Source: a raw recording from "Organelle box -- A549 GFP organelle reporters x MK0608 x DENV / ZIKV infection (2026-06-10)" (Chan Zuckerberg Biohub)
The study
Live human A549 lung adenocarcinoma cells, each well carrying one GFP organelle marker and one mCherry virus reporter, are filmed with or without dengue or Zika virus, and with MK-0608 (an inhibitor of viral genome replication) or its solvent DMSO.

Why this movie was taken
It is one of 16 fields of Zika-infected, DMSO-treated cells (well C4); companion movies show uninfected and MK-0608-treated wells. Fields of one well may overlap and are not independent replicates. Top left: GFP-SEC61B (endoplasmic reticulum). Top right: label-free phase, one plane. Bottom left: mCherry pAL17, a ZIKV translocation sensor; from general knowledge, not the record, such sensors are anchored in the endoplasmic reticulum and enter the nucleus once cut by the viral protease. Bottom right: merge, GFP green, mCherry magenta. Spinning-disk confocal; GFP is a maximum projection that may not span the whole cell depth. Four frames, at 0, 6, 12 and 18 h after the first; filming began a few hours after virus was added, exact time and dose not given. 0.352 µm per pixel. Gamma 0.7, fixed contrast; bright parts can saturate. No bleaching, drift or focus correction. Cells can move, divide or detach unseen between frames.

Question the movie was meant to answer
Do the ER marker, the sensor's distribution and cell appearance change over 18 h in Zika-infected, vehicle-treated cells, and if so when and in which cells?

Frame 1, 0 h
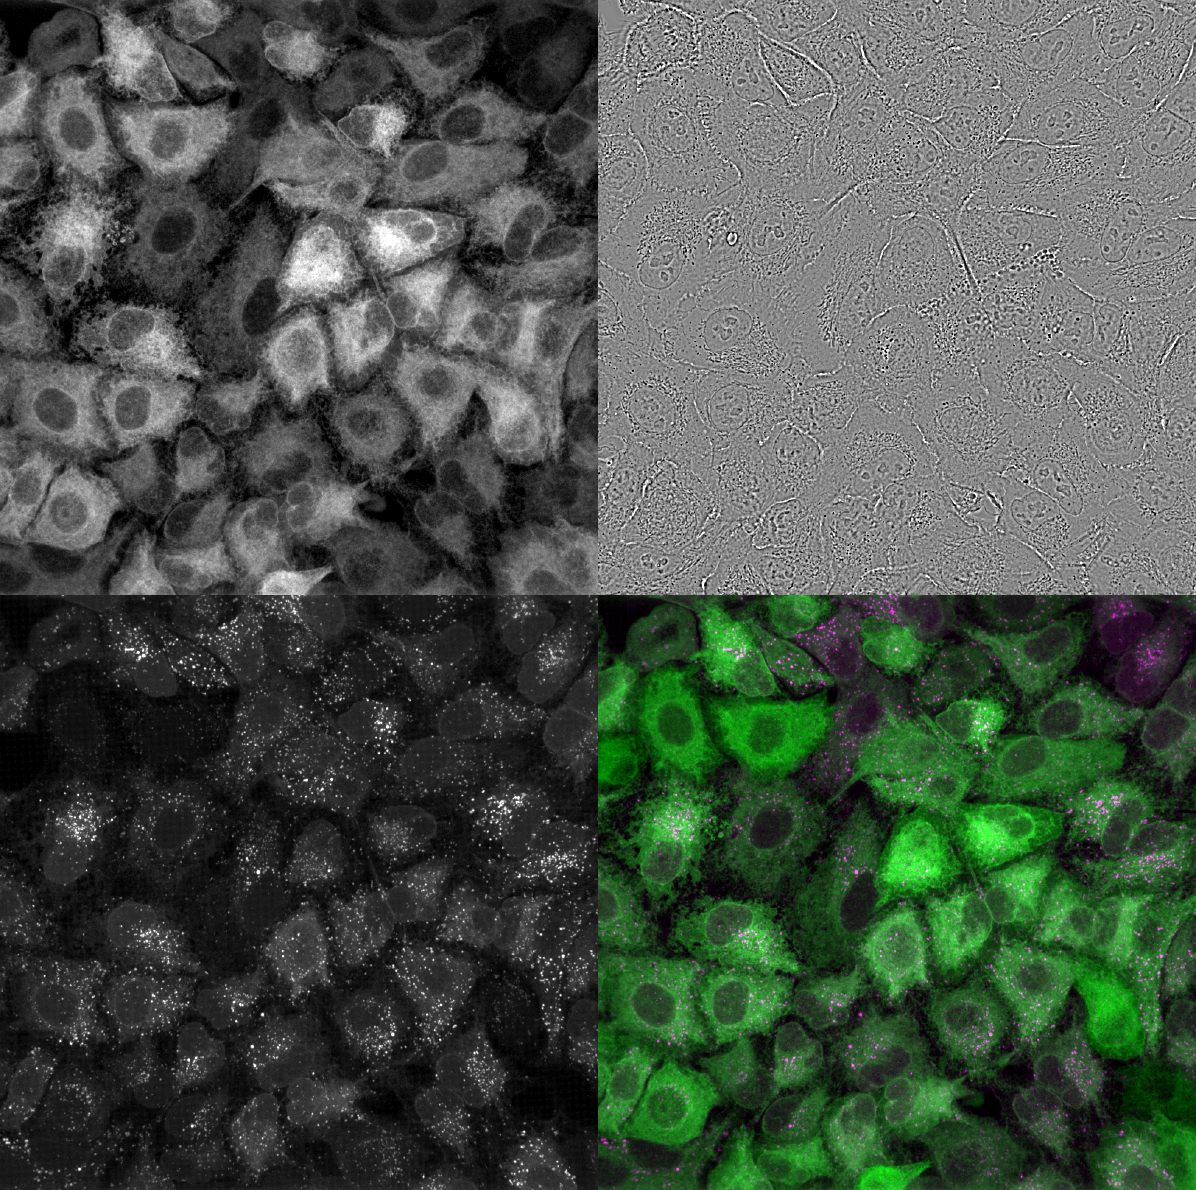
These A549 cells form a nearly confluent epithelial sheet in which the endoplasmic reticulum (ER) is both the cell's protein factory and Zika's workshop. SEC61B belongs to the translocon that threads new proteins into the ER. In other studies, flaviviruses translate their polyprotein there, cut it with the NS2B-NS3 protease, and fold ER membrane into replication compartments, often massed beside the nucleus. The sensor should report that protease: cleavage would free mCherry to enter the nucleus. With only DMSO present, nothing blocks genome replication.

The ER still looks ordinary in most cells: SEC61B marks a fine network reaching the periphery and rims the smooth, dark nuclei. Several cells concentrate it on one side of the nucleus, but cell thickness or marker level could explain that as well as early remodelling. The sensor lies mainly in cytoplasmic puncta, often clustered near the nucleus, probably lysosomes holding acid-resistant mCherry. Some nuclei carry a faint diffuse signal, but none stands out strongly, so clear protease activity is not yet evident; infection may simply be too early, and weak sensor expression could hide it. Cells vary widely in both reporters, so each needs comparison with itself. Phase shows flat, attached cells with intact nuclei and nucleoli, and no widespread cytopathic effect.

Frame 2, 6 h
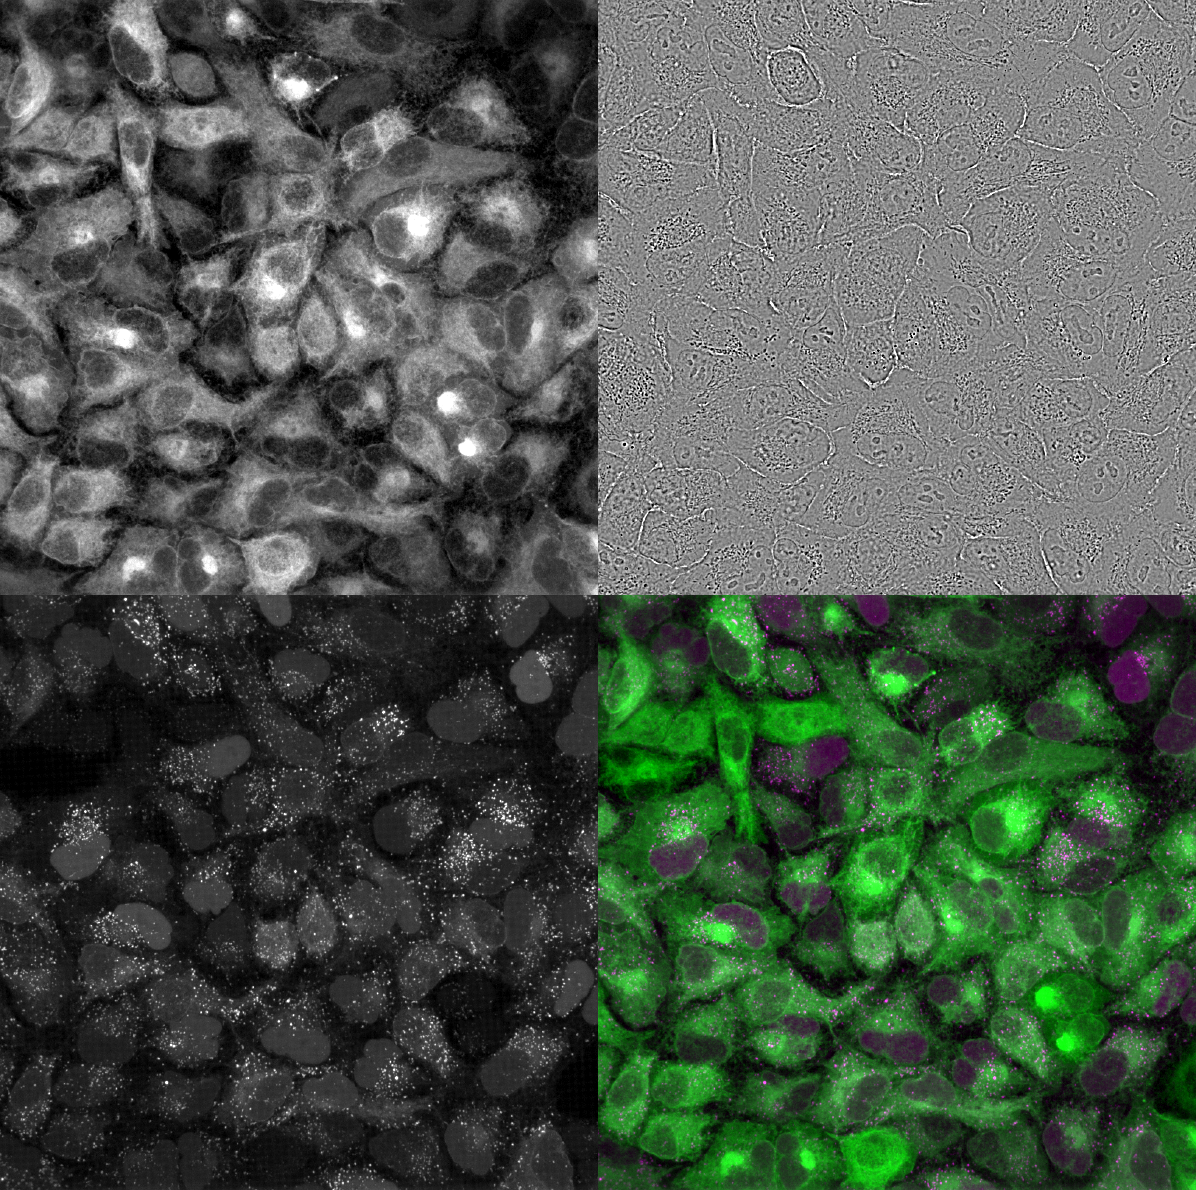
The ER is being reorganised ahead of a clear protease signal. In about a dozen cells SEC61B has gathered into a compact, very bright mass against the nucleus, and about as many others show a looser gathering, while dimmer ER still reaches the periphery. Some neighbouring nuclei are indented, as if the mass presses on them. This fits the juxtanuclear replication region described for Zika, where ER clusters grow, merge and converge beside the nucleus (PMC10754076), though SEC61B does not mark viral RNA.

Zika protease has probably become active in some cells. About five nuclei are clearly filled with smooth, diffuse mCherry, as expected if NS2B-NS3 frees it from the ER, and others have brightened more weakly; at 0 h none stood out. The cytoplasmic puncta persist, consistent with a separate, probably lysosomal pool.

Most SEC61B masses therefore lie beside nuclei that are not clearly filled. Either ER is packed before much sensor is cut, or cleaved sensor needs time to accumulate before it shows. One adjacent pair has striking masses but little sensor signal anywhere, so weak expression may hide cleavage there. Infection is evidently asynchronous. Cells have moved too much to trace most masses back to earlier ER asymmetry. Phase shows the sheet still largely attached, so remodelling precedes widespread cell death.

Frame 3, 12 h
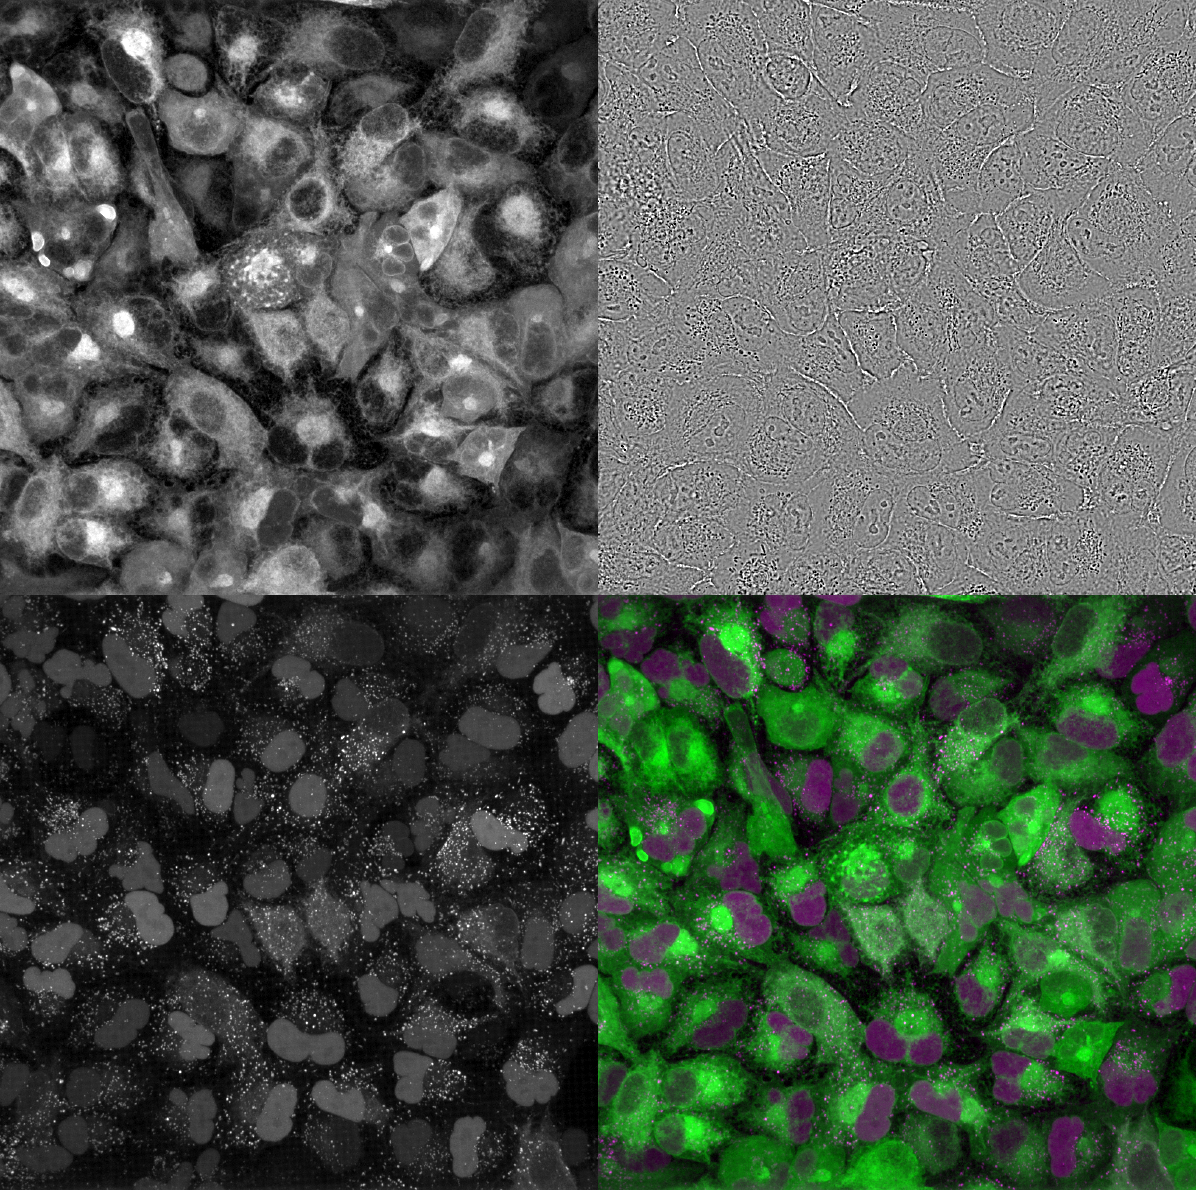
Viral protease activity now probably becomes evident across much of the sheet: clearly sensor-filled nuclei rise from about five to nearly thirty, and ER condensation has become common. Near the top, one cell whose nucleus was nearly sensor-free now has a filled nucleus beside a new SEC61B mass. In many cells the nucleus bends into a kidney or lobed shape around the mass, as the 'bean-shaped' nuclei beside Zika's ER compartment do in astrocytoma cells (PMC8699624). Packed membrane and perhaps its cytoskeletal surround probably push it aside. Peripheral ER looks sparser, as if drawn inward.

The two signs now coincide in most cells with a mass, so the sensor has largely caught up with the ER change. Some cells still keep spread ER and cytoplasmic sensor, including a central pair, so they are probably uninfected or at an earlier stage.

ER also takes other forms. In several cells SEC61B has lost its reticular look and spreads evenly through the cytoplasm around one small bright spot; thin ER sheets, or reporter no longer held in a network, could both do this. The striking pair from 6 h, if correctly followed, has changed in this way, so a large mass can shrink again. One cell carries bright clumps over its nucleus, and another, with a sensor-filled nucleus, has rounded blobs at its edge. Phase still shows a largely attached sheet.

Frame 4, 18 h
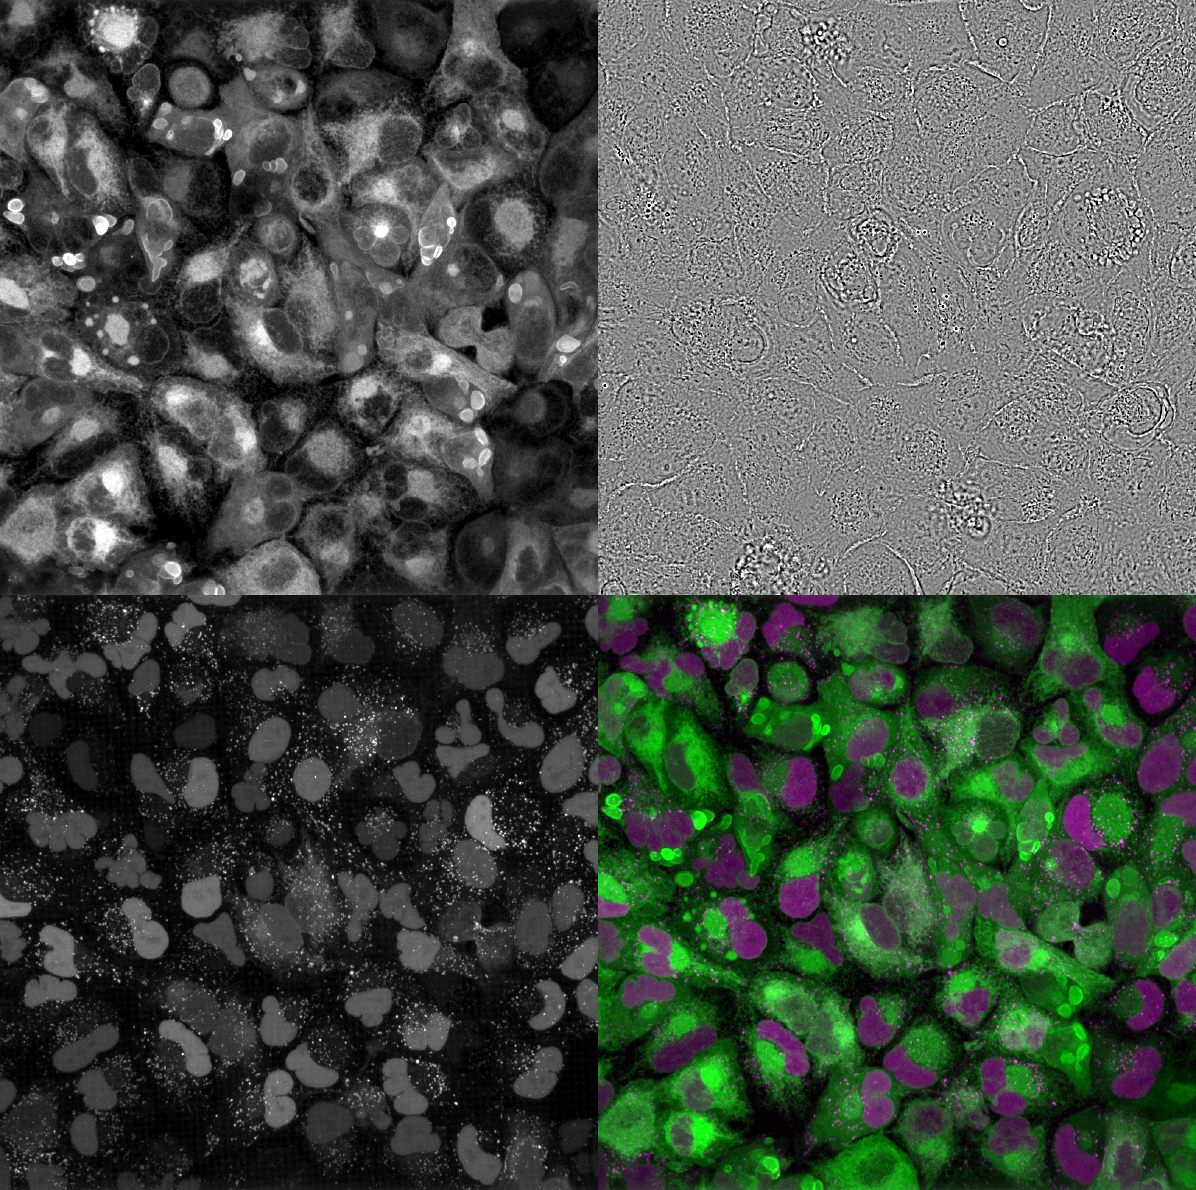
Remodelled ER now forms a new structure in many cells, and a minority of cells look damaged. SEC61B-bright oval rings and blobs, mostly 2.5 to 6 µm long and rare at 12 h, line the edges of many cells. The pair with striking masses at 6 h and smooth SEC61B at 12 h, if correctly followed, now bears them, so rings can follow condensation. Some ring-bearing cells have sensor-filled nuclei and others little sensor; that pair had little sensor throughout. An uninfected field filmed alongside has almost none, which argues against reporter overload alone. ER whorls are one candidate: in other cells strong ER stress makes oval SEC61B rings up to 5 µm, and extra SEC61B does not promote them (PMC8026990). Swollen ER or blebs remain possible.

Phase shows clusters of vacuoles or blebs and several rounded cells; one cluster overlies small sensor-bearing fragments, probably a dying cell. Uninfected wells also hold occasional rounded or blebbing cells, so these signs alone are not specific. In one upper cell, a ring of vacuoles encircles a broadened SEC61B mass while its sensor-filled nucleus bends into a crescent. Zika elsewhere causes ER-derived vacuolation (PMC6971992), but these vacuoles lack a clear SEC61B rim. The cell with bright clumps has contracted and rounded, perhaps dying.

Sensor-filled, lobed nuclei remain widespread. One of the central pair probably now has condensed ER beside a sensor-positive nucleus, while its partner keeps spread ER. Another upper cell still resists both changes.

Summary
Zika uses the ER of these A549 cells to translate, process and replicate its genome, and DMSO leaves replication unblocked. At 0 h most cells kept a spread SEC61B network around smooth nuclei, and the sensor lay mainly in cytoplasmic puncta. By 6 h about a dozen cells had packed SEC61B into a very bright mass beside the nucleus and others had begun to, but only about five nuclei were clearly filled with mCherry. By 12 h nearly thirty were, as expected if viral protease had cut the sensor, and the two changes usually coincided. Many nuclei bent or lobed around the mass while peripheral ER looked sparser, suggesting that existing ER was gathered inward; in several other cells SEC61B turned smooth around a small bright spot. By 18 h SEC61B-bright rings and blobs lined many cells, and a minority showed vacuoles, blebs or rounding. Most of the sheet stayed attached. Cells changed at different times, and a few kept spread ER and cytoplasmic sensor, probably because infection was later or absent.

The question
Largely answered, by comparison with companion wells. ER condensation appears mainly between 0 and 6 h and spreads to 18 h; the sensor shifts clearly between 6 and 12 h; rings and visible damage come mostly by 18 h. A second field of this well repeats the ER and sensor sequence. An uninfected DMSO field shows no condensed masses after 0 h, no sensor-filled nuclei and almost no rings, so these changes go with infection. In two fields of one Zika well given MK-0608, masses and nuclear sensor were scarce until 12 h, and by 18 h masses were fewer than half as many as here. The changes thus depend on genome replication, and the drug seems to delay or reduce them rather than abolish them. Rounded and blebbing cells also occur uninfected, so cell damage is the least specific readout. Sensor puncta lose brightness in uninfected cells too, so their dimming is not evidence of cleavage. Weak sensor expression may hide cleavage in some cells, movement prevents tracing most of them, and each condition is one well.

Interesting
1. Nuclei become kidney-shaped or lobed around the ER mass from 6 to 18 h. I am confident of the shape change, but not of the mechanism. In A549 cells, depolymerising microtubules inhibited one-sided clustering of flavivirus replication sites (PMC13288479), whereas live imaging elsewhere found Zika's ER clusters move without microtubules or actin (PMC10754076). Label tubulin, vimentin and lamin, and depolymerise microtubules after infection.

2. SEC61B-bright rings and blobs appear at cell edges, few at 12 h and many by 18 h, including in cells whose ER had condensed and then turned smooth. I am sure they appear and that they go with infection, but unsure what they are. ER-stress whorls (PMC8026990), swollen ER and blebs all fit. Use electron microscopy, a luminal ER marker and a PERK inhibitor.

3. ER condensation becomes widespread before most nuclei fill with sensor. Viral membrane proteins may gather ER while little sensor has yet been cut, or cleaved mCherry may simply take hours to accumulate. My confidence in the population order is good, but not for single cells. Film every 15 to 30 minutes, follow single cells, and stain NS3 and double-stranded RNA at the end.

